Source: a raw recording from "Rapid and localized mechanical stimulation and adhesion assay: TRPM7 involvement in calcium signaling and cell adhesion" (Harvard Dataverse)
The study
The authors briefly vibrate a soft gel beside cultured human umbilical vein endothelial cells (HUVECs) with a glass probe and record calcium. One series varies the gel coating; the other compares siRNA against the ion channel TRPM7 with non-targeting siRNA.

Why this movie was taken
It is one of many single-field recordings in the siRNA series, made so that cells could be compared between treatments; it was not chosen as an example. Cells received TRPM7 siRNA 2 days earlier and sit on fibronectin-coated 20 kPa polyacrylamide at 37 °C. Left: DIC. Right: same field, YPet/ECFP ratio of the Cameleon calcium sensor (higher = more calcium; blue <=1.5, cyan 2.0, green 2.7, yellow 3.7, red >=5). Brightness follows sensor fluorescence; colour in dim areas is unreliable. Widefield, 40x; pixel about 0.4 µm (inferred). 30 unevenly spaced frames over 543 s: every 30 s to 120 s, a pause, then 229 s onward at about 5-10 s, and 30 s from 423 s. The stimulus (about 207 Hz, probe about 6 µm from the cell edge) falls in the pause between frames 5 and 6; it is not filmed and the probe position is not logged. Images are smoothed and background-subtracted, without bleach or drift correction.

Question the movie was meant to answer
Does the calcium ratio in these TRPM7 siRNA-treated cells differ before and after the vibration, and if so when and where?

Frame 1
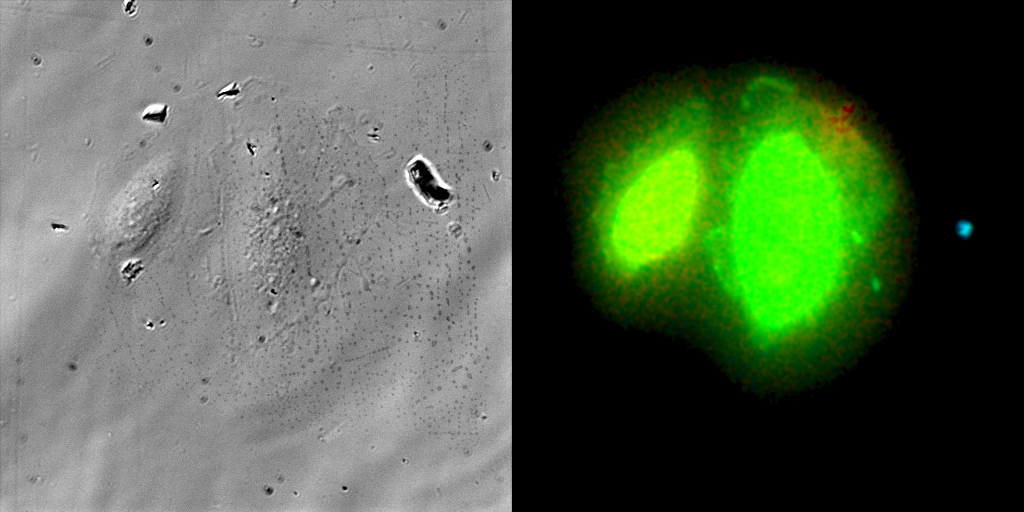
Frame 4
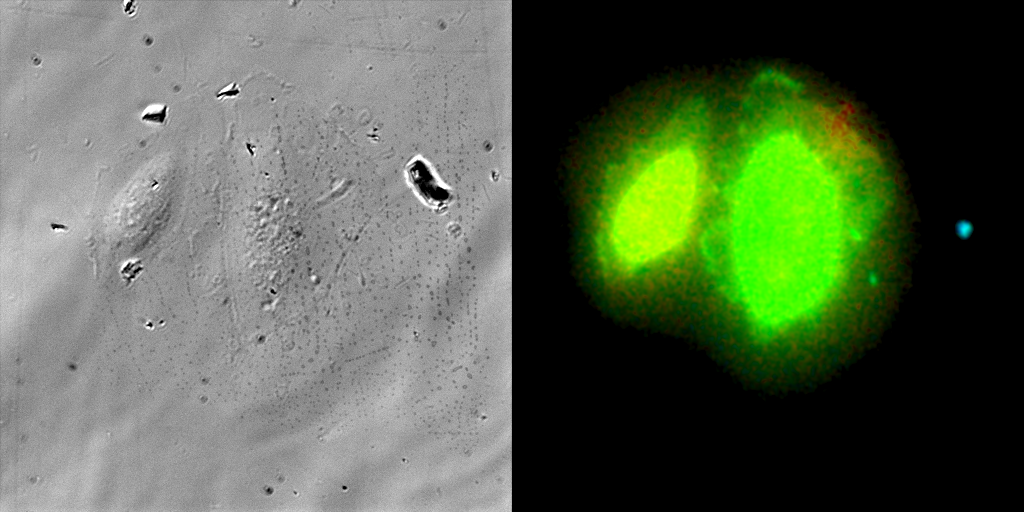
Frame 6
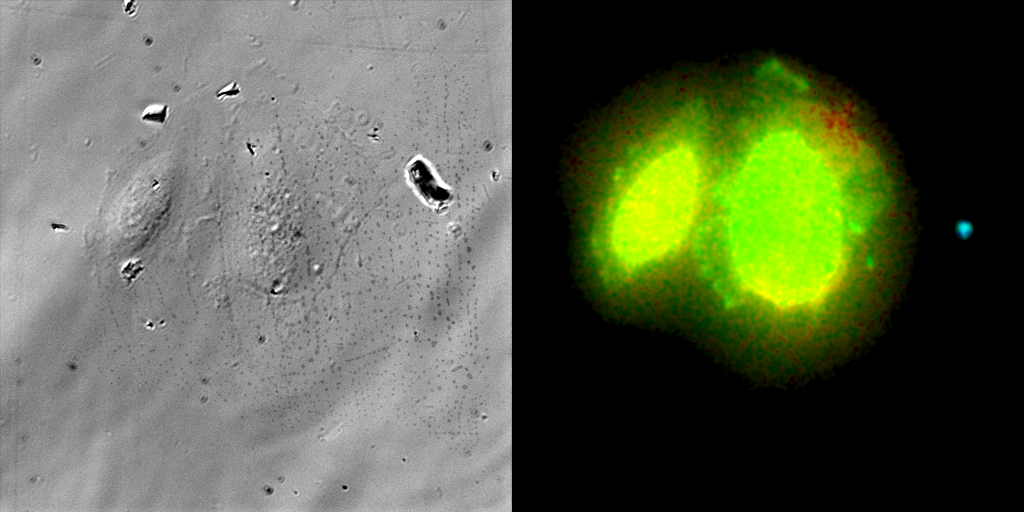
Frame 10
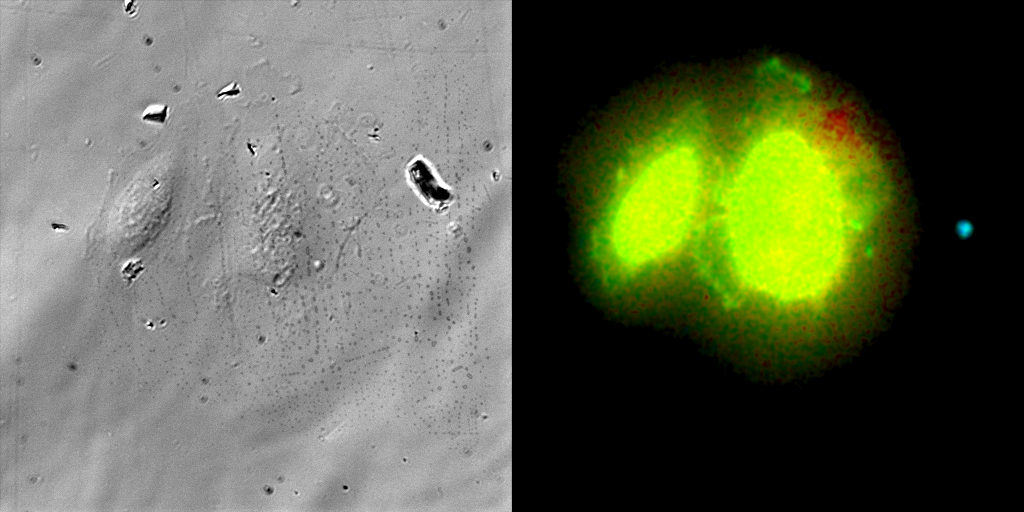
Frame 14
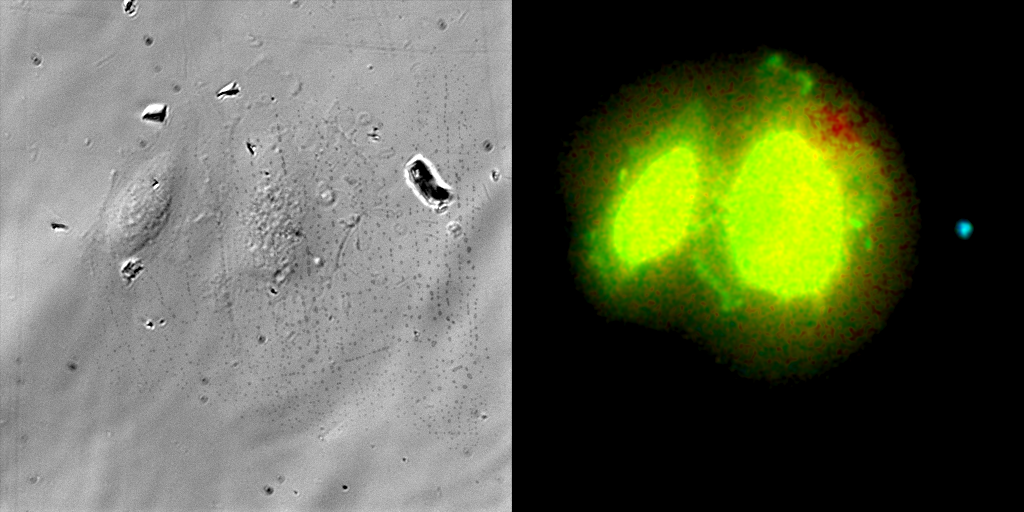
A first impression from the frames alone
The cell end with the first calcium rise shortens by about 7 µm while the upper end stays put, and the body widens and rounds. Seen: between frames 5 and 6 the tapered end is lost and becomes blunt. The upper end barely moves, and over the next frames the oval body becomes slightly broader as well as shorter. Slow retraction at this end was already under way before the vibration. Inference: local myosin contraction driven by calcium, or elastic recoil after adhesions let go, could both displace cytoplasm sideways. The already retracting end may also be mechanically primed to respond. Order within the gap is unknown.

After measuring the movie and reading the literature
Cell end nearest calcium rise pulled inward
After a brief vibration of the gel, the end of one blood-vessel cell where calcium was highest was found pulled in by about 7 micrometres while its other end stayed put; only one other cell of the seven with a clear calcium rise did this clearly beyond its earlier creep, and the cause was not tested.

What cannot be decided comes first. The vibration fell in an unfilmed 109 s gap, the probe side is not logged, and no unstimulated movie, inhibitor or adhesion marker was available. Cause and mechanism are therefore untested.

The shortening is real in this one cell. Its lower bright edge crept 5 px over 120 s, then stood 17 px (about 7 µm) higher after the gap and 26 px higher by frame 14, while the upper end moved 2-3 px. Creep explains 1.5-6 px. Smoothing, background subtraction or display scaling could shift a brightness edge by 2-3 px, and do account for part of the apparent widening. They cannot produce the retraction: four levels agree, the neighbour's edge stayed put, and in unprocessed-looking DIC a bright bead on the cell moved 10 px across the gap. Widefield projection could turn height changes into outline changes, so the slight broadening and rounding is weak.

The lower end also had the clearest calcium step, 3.01 to 3.50; the step at the top is within the upward drift of the ratio before the stimulus. The edge was still moving fast when imaging resumed and slowed over about half a minute. This suits a release late in the gap, but myosin activity could give the same curve.

Across six movies, eight cells were measured and seven had a clear calcium rise. Loss of the calcium end beyond earlier creep is clear in two of seven (this cell and one non-targeting siRNA cell) and partial in a third. Three movies show calcium rises without clear retraction there, so calcium alone did not suffice, and the event is not confined to TRPM7 siRNA. The calcium peak lies on the lower side in seven of eight cells, which suggests a habitual probe side and confounds the priming idea. Correlations of calcium with earlier slope run from -0.55 to +0.68, so priming is not supported. One cell shortened slightly without earlier creep, and two others had noisy inward slopes without clear loss.

I prefer local gel strain as the common cause of calcium entry and adhesion loss at the near end (about 60%). Calcium-driven contraction alone and coincidental tail release remain open.

The text of the source paper that I read and searched does not mention shape change. The nearest opened paper, PMC3203865, shows that calcium responses in this assay need actomyosin; edge retraction linked to PIEZO1 is known in keratinocytes. What remains new is small: a one-sided shortening in a few cells. The useful test is to score end loss against earlier creep in the full dataset, with sham probe placement filmed through the gap.

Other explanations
1. Calcium-driven myosin contraction alone (about 20%). For: place matches; correlation of calcium with radius change also negative in D2-C5 left (-0.83), D2-C5 right (-0.68) and NONTARG 2011-01-10 (-0.69). Against: correlation is +0.53 in D1-C8, +0.43 in D1-C6, +0.01 in NONTARG 2011-01-03, although threshold edges are poor in those dim cell ends. The main cell's ratio stays up while retraction slows, but ratio drift makes this weak.
2. Spontaneous tail release that happened to fall in the 109 s gap (about 15%). For: steady creep beforehand. Against: fast movement was still running when imaging resumed, and another cell lost an end across its gap. Untestable here without unstimulated movies.
3. Earlier retraction primes the calcium start: not supported and confounded with probe side. Correlations of calcium with earlier slope: main -0.45, D1-C8 +0.68, D2-C5 left -0.55 and right 0.00, D1-C6 -0.31, NONTARG 2011-01-10 -0.41, NONTARG 2011-01-03 +0.05.
4. Drift, focus or display: rejected for the retraction; explains part of the widening.
5. Lasting gel deformation (about 5%): not testable, no gel markers.

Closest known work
Nearest opened: PMC3203865 (keyword passages), same group: HUVECs, Cameleon, vibrated gel; the calcium response needs actomyosin (ML-7, cytochalasin D). Same assay; the passages read report no retraction. Left as new: one-sided end shortening after this stimulus, in one cell plus one clear and one partial repeat.
PMC8577841 (keyword passages): keratinocytes; PIEZO1 enrichment aligns with edge retraction, and Yoda1 raises edge velocity, more for retraction. Same link of a mechanosensitive calcium channel to local retraction; differs in cell, channel, time scale and stimulus.
PMC6414652 (keyword passages): fibroblasts in fibres; trailing adhesion failure gives sudden recoil and translocation. Same release idea; no vibration.
PMC2675060, PMC2917357 (search abstracts only): transient stretch can fluidise cells and lower traction, which bears against a simple immediate contraction.
Leads not read: Lee 1999, Doyle 2004 on fish keratocytes, stretch-activated calcium and traction (titles).

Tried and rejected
Drift and display level as causes of the retraction. DIC specks as gel markers (optical dirt). Earlier retraction predicting the calcium site. Calcium as sufficient for retraction (3 movies without it). My first wording, that three clear cases shared earlier creep and that non-creeping ends do not shorten, was withdrawn: D2-C5 left exceeds its creep in one sector only, and D2-C5 right shortened slightly without creep. Sector radii in dim or merged cells are unreliable (+39 px in D1-C6, +22 px in NONTARG 2011-01-03, +12 px in the main neighbour are threshold or merging effects). NONTARG 2011-01-03 also shows -9.5 px at 292 degrees, beside its calcium peak at 225-247. Searches 24-26 and 31-36 found no report of this event.

